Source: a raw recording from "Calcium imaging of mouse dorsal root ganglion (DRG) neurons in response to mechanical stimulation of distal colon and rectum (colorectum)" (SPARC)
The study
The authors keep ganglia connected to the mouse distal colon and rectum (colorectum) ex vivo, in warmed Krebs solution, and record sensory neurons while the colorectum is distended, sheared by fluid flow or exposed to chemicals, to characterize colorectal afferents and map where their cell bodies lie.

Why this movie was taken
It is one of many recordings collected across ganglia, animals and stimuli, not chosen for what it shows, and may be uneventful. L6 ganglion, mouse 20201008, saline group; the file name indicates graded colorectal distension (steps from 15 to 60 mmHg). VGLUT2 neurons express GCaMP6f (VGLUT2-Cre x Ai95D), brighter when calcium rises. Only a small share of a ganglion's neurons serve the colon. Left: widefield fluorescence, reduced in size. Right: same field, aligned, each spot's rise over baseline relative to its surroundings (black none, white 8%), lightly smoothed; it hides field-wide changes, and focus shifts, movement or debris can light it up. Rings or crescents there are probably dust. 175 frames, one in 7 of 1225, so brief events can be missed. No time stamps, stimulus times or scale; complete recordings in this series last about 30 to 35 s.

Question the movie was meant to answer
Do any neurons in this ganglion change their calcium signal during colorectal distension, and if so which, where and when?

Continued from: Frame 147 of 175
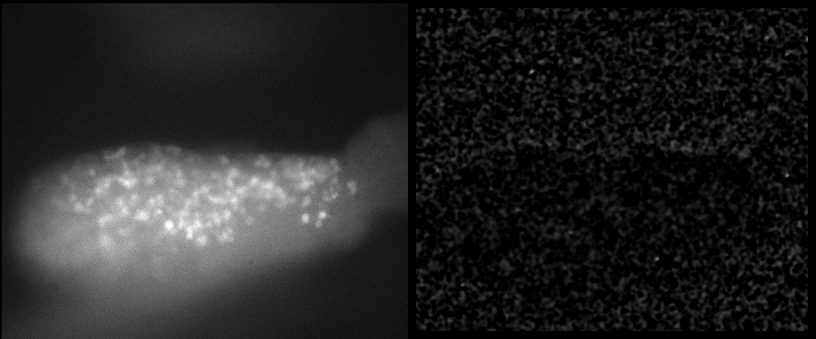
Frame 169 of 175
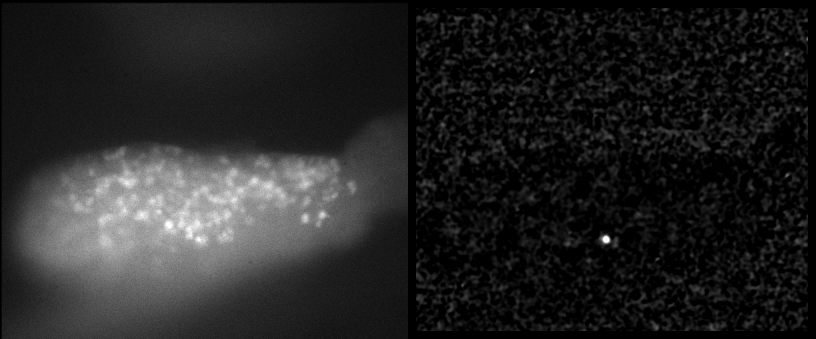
A third neuron starts to fire at the lower margin of the soma band, well away from the mid-band candidate, which stays silent. Its soma lifts slightly above background about 2.6 s ago, steps up near 1.7 s ago, pauses, and then brightens steadily to a strong, compact peak now. A climb this long needs repeated calcium entry, so the cell is probably discharging a sustained or accelerating train that outpaces extrusion, rather than one short burst. The brightening fills only one side of a larger resting soma, so the active cell may be a smaller neuron overlapping it.

The ganglion holds still and the wavy patch stays absent, so movement does not explain the rise. No new pull has occurred since the probable release of the fourth pressure step, so this discharge begins about 4 to 5 s after the distension ended. That argues against a direct response to a step, and against a high-threshold cell recruited by rising pressure; a delayed effect of the distension or spontaneous firing would fit better.

The second neuron, at the free end, shows one faint, brief rise early on, close to noise. The candidate's silence now exceeds 10 s since its last burst.

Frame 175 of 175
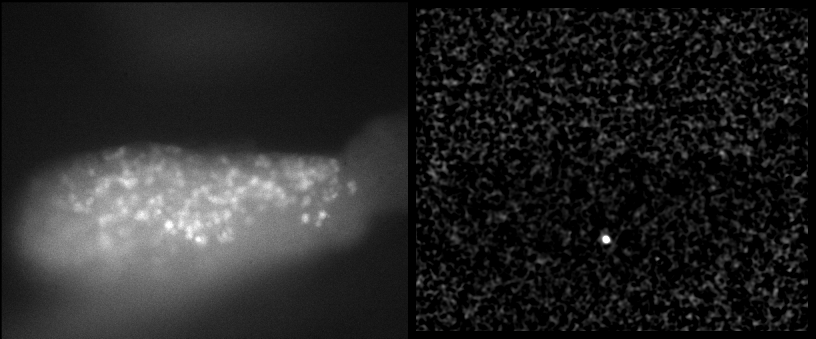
The third neuron, at the lower margin of the soma band, still carries a high calcium load as the recording ends. Its soma stays compact and rises a little further over about 1.1 s, with no clearing phase. Continued spiking probably keeps calcium entry slightly ahead of extrusion, although the map's ceiling hides the top of the signal. The ganglion stays close to its resting position, so this discharge continues without any visible pull from the gut.

The mid-band candidate and the second neuron remain silent. A dim patch at the ganglion's far end and a faint band along its margin come and go together, more like slight drift than firing. The grainier final frame affects the whole map.

The recording thus shows one repeatedly active neuron, a second with one clear transient and a few weak ones, and a third that fires only at the end, without wider recruitment. Four regular pulls on the ganglion probably mark the pressure steps. The first neuron began with the first pull and stopped before the last release, which makes it the best candidate for a distension response, but its bursts are only loosely tied to the steps. The third neuron fired after them.

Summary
VGLUT2-lineage somata in this L6 ganglion load calcium when spikes invade them and voltage-gated channels open. GCaMP6f brightens, then fades as calcium is cleared. Assuming about 32 s in total, most neurons showed no detectable response. A mid-band neuron began rising near 1.5 s (frame 8) and fired repeated bursts, often with incomplete clearance between them, the last near 21 s (frame 112). A second neuron, at the end away from the adjoining tissue, fired once clearly near 14 s (frame 76), with weaker rises at 57, 62 and 94 and a doubtful one at 155. A third, at the band's lower margin, began loading near 28–29 s, climbed for about 2 s and stayed bright to the end.

The ganglion was pulled and released four times, at frames 8–32, 40–65, 73–98 and 105–130: holds of about 4.6 s, separated by about 1.5 s. Its internal deformation grew with each hold, about 0.15, 0.3, 0.4 and 0.7 pixels of the reduced image. Other distension recordings of the series move at the same times; a shear recording does not. This matches the four 5-s steps of 15, 30, 45 and 60 mmHg used in similar work (PMC6513768), so the pulls probably mark the pressure steps.

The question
Largely answered for which, where and when; only partly for cause. Three neurons change their calcium signal. The mid-band cell is silent before the first probable step, fires in all four, and is silent from before the last release to the end, which suits a low-threshold, adapting afferent. Yet one burst began about 0.7 s before the second step, another came a second into the third, and its rises favour the steps only marginally (83% of the summed rise in 59% of the time; about 6% of time-shifted versions do as well). The free-end cell fired at the onset of the third step but not at the fourth. The lower-margin cell fired only about 4–5 s after the last release, so it is not a direct step response. The step times are inferred from movement, not from a pressure record. Patches that accompanied movement do not count as responses.

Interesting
1. Movement of the ganglion appears to report the stimulus. I am fairly confident, because the timing repeats across recordings and the deformation is graded. Logging pressure with the camera frames, and distending with the pelvic nerve cut but mechanically attached, would test this and separate traction on the ganglion from drive by gut endings.

2. The mid-band neuron's bursts are loosely tied to the steps. It may be a low-threshold afferent with adaptation, or a spontaneously active cell. A cell at about the same place in another recording of this ganglion (Lyr1) also kept firing after the last step, although its identity there is unproven. Confidence in distension drive is moderate to low. Repeated and randomized steps, no-distension controls and a colorectal tracer would decide.

3. The lower-margin neuron starts a long discharge once the gut is probably relaxed. It could be a delayed after-effect of the strongest step, spontaneous firing, or a neuron serving another organ. Confidence in the timing is high, in any cause low. Recording for a minute or more before and after distension would show whether such late discharge follows it.

